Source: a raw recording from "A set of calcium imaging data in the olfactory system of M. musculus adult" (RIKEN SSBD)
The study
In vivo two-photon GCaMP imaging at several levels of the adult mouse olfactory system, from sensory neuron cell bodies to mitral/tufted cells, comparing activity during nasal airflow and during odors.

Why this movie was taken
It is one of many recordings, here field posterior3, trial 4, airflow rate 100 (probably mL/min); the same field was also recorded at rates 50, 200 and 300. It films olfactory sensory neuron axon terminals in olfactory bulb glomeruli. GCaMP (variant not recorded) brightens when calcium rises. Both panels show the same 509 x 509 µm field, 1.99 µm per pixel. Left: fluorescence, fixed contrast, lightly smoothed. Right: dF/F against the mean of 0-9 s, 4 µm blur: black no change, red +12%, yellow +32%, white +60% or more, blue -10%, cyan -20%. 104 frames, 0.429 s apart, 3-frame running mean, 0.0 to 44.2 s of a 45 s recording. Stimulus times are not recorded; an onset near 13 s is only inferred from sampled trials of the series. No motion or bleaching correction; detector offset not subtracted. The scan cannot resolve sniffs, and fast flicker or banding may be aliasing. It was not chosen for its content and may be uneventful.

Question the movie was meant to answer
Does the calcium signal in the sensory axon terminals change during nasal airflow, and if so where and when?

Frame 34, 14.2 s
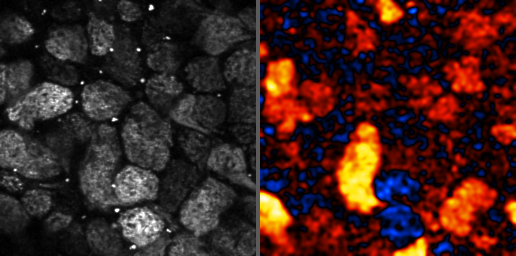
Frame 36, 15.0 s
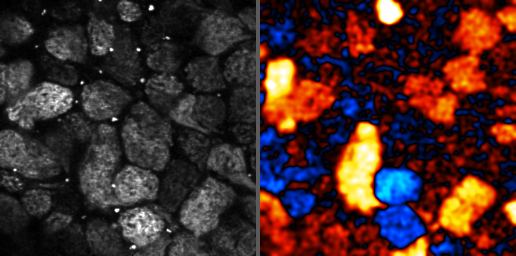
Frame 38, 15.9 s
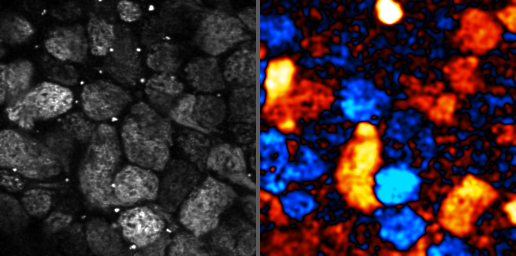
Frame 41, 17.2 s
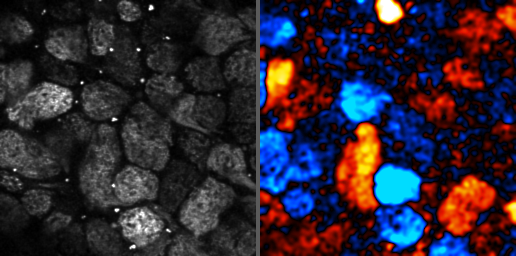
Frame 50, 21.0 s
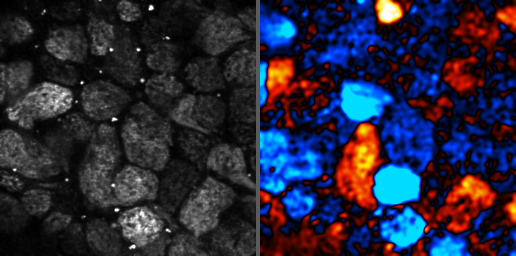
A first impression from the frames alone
Resting calcium is lost quickly at onset but returns slowly and at staggered times after the presumed offset. Frames: the upper bright glomerulus dims as a unit from about 14.2 s and is near or beyond 20% down by 15.9 s. After the excited terminals start falling at about 24 s, it stays clipped until about 26.2 s and takes until about 33-34 s to approach flicker. Its bright partner began dimming with it but recovers seconds earlier. Knowledge: a fall below baseline means calcium was present to lose, so these terminals probably had resting or breathing-driven activity. Inference: fast loss with slow return fits moving air washing out a ligand that normally drives these receptors (ambient, exhaled or mucus-borne odor), which then re-accumulates at a receptor-specific rate. Slow GABA-B or dopamine inhibition that outlasts its trigger is the main rival. The notes do not consider washout.

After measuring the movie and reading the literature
Air dims some smell terminals; they recover slowly
In six of six trials of one field in a mouse's olfactory bulb, one bright cluster of smell-nerve endings dimmed within about two seconds of presumed nasal airflow and took two to four times longer to brighten again, later than its bright neighbor; why is unknown.

First, what could not be tested: no cell bodies, no antagonists, no filtered-air or zero-flow trial, and the flow times are inferred. The cause is therefore open, and the one test of washout that the data allow went against it.

What is seen is solid but narrow. In the main movie the upper bright glomerulus is flat to 2%, then loses 36% of its fluorescence with a time constant of 1.5 s and regains it with 4.7 s. Its bright partner loses 18% and is back about nine seconds sooner. After removing slow field drift, the upper glomerulus recovers more slowly than it dims in 6 of 6 trials of this field (1.3-2.0 s against 4.6-5.8 s) and reaches half-recovery 1.5-3.4 s after the partner in 6 of 6. The glomerulus above the elongated one does the same in 5 of 6. The partner does not: symmetric kinetics suffice in 5 of 6 and run the other way in one. So slow return is a property of some glomeruli, and all trials come from one field.

Could processing have made it? The running mean is in the model, drift was removed, clipping and halo were checked. None explains it. A floor on the signal could: slow symmetric kinetics cut off at a floor fit nearly as well in 2 of 6 trials, though worse in 4. The late return relative to the partner survives either way.

Washout predicts faster loss at higher flow. Loss is not faster from rate 50 to 300 (1.9, 1.3-1.7, 2.0, 1.7 s), but the dip is already near full depth at 50, so the test is weak. Lateral inhibition from excited glomeruli is strained because pooled excitation rises about twelvefold while the upper dip stays -33 to -40%; a saturated circuit escapes this. Mechanical suppression and a slowly clearing inhibitory contaminant fit about as well as washout. I put an origin in the nose at about 50%, washout at 18%, bulb inhibition at 25%.

The record has no text and the probable source, Iwata et al. 2017, could not be opened; the file name ties the series to its Figure 1D. The nearest paper opened, PMC13116878, shows airflow-dependent, glomerulus-specific resting activity with a small ambient-odor share, and PMC7335155 shows odor inhibition in these terminals. I found no account of glomerulus-specific recovery after airflow, in a limited search. Flows below 50, filtered air and cell-body imaging would separate the explanations.

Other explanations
Shares of cause. Nose (about 50% together): washout 18%, mechanical or thermal suppression 17%, inhibitory contaminant in the air line that clears slowly 15%.
1. Mechanical or thermal suppression of the sensory neuron, 17%. For: L and Left deepen with rate. Against: U does not.
2. Inhibitory contaminant, 15%. The mirror image of washout and equally compatible; air purity not recorded.
3. Lateral presynaptic inhibition (GABA-B, D2), 25%. For: U starts (fit 13.4-14.0 s) within about half a second of the excited neighbour (13.7 s), L and Left deepen as excitation grows, and metabotropic inhibition can outlast its trigger (established knowledge). Against: U unchanged over a roughly twelvefold rise in pooled positive signal, though a saturated circuit escapes this.
4. Centrifugal or arousal modulation, 10%. Against: fixed latency and opposite signs in neighbours.
5. Unassigned, about 12%.
6. Optical or processing artefact, under 3%. Dark pixels 0.007-0.009, registered, subregions of U agree in depth to a few points and in fraction of dip left, asymmetry survives detrending.

Separate from cause: a signal floor may create part of the loss/return asymmetry. Mixed excitation and suppression probably shapes A (brief rise in some trials; dip -0.37 at rate 50, -0.20 at 300) but does not explain U.

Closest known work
Nearest opened: PMC13116878. Same: stable glomerulus-specific resting activity that depends on airflow. Differs: plugging a nostril lowers activity, ambient odor contributes little and clean air made no significant change; the indicator labels several cell types; no seconds-scale loss and recovery in the passages read. The small ambient-odor share argues mildly against washout. Left as new: an airflow-linked fall in some OSN terminals with a return time that differs between two neighbouring glomeruli.
PMC7335155 (opened): inhibitory responses in OSN terminals to odors, and the GABA-B argument. No airflow, no recovery kinetics found.
PMC6597857 (opened): clean-air inhalation suppresses some tufted and mitral cells; none reported for OSN terminals in the passages read.
PMC13684750 (opened): metabolism-generated odorants in the nose give delayed signals; no airflow washout in passages read.
PMC9352350 (opened): OSN glomerular odor maps; term search found no matching suppression.
PMC7443284 (Xu et al.): tried, not available.
Inagaki et al. 2020 (widespread inhibition in mouse OSNs): known only from citation in PMC7335155, not opened.

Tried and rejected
Drift, duplicate frames, gain, clipping and running mean checked; halo by U subregions; slow field drift by detrending. Symmetric kinetics rejected for U in 6 of 6; the floor model is not rejected in 2 of 6. My first-draft statements corrected: that Left never shows slow recovery (it does in 100_4 and 100_2 after detrending), and that L's recovery clearly lengthens with flow (mostly drift). Segmentation in a check merged U with L (S8), so its core/rim values were discarded. Recovery-order rank correlations used five segments (rho 0.5-0.9 among rate-100 trials), too few to carry weight. A's rate-300 onset fit and the rate-50 pooled-excited ratio are not used.

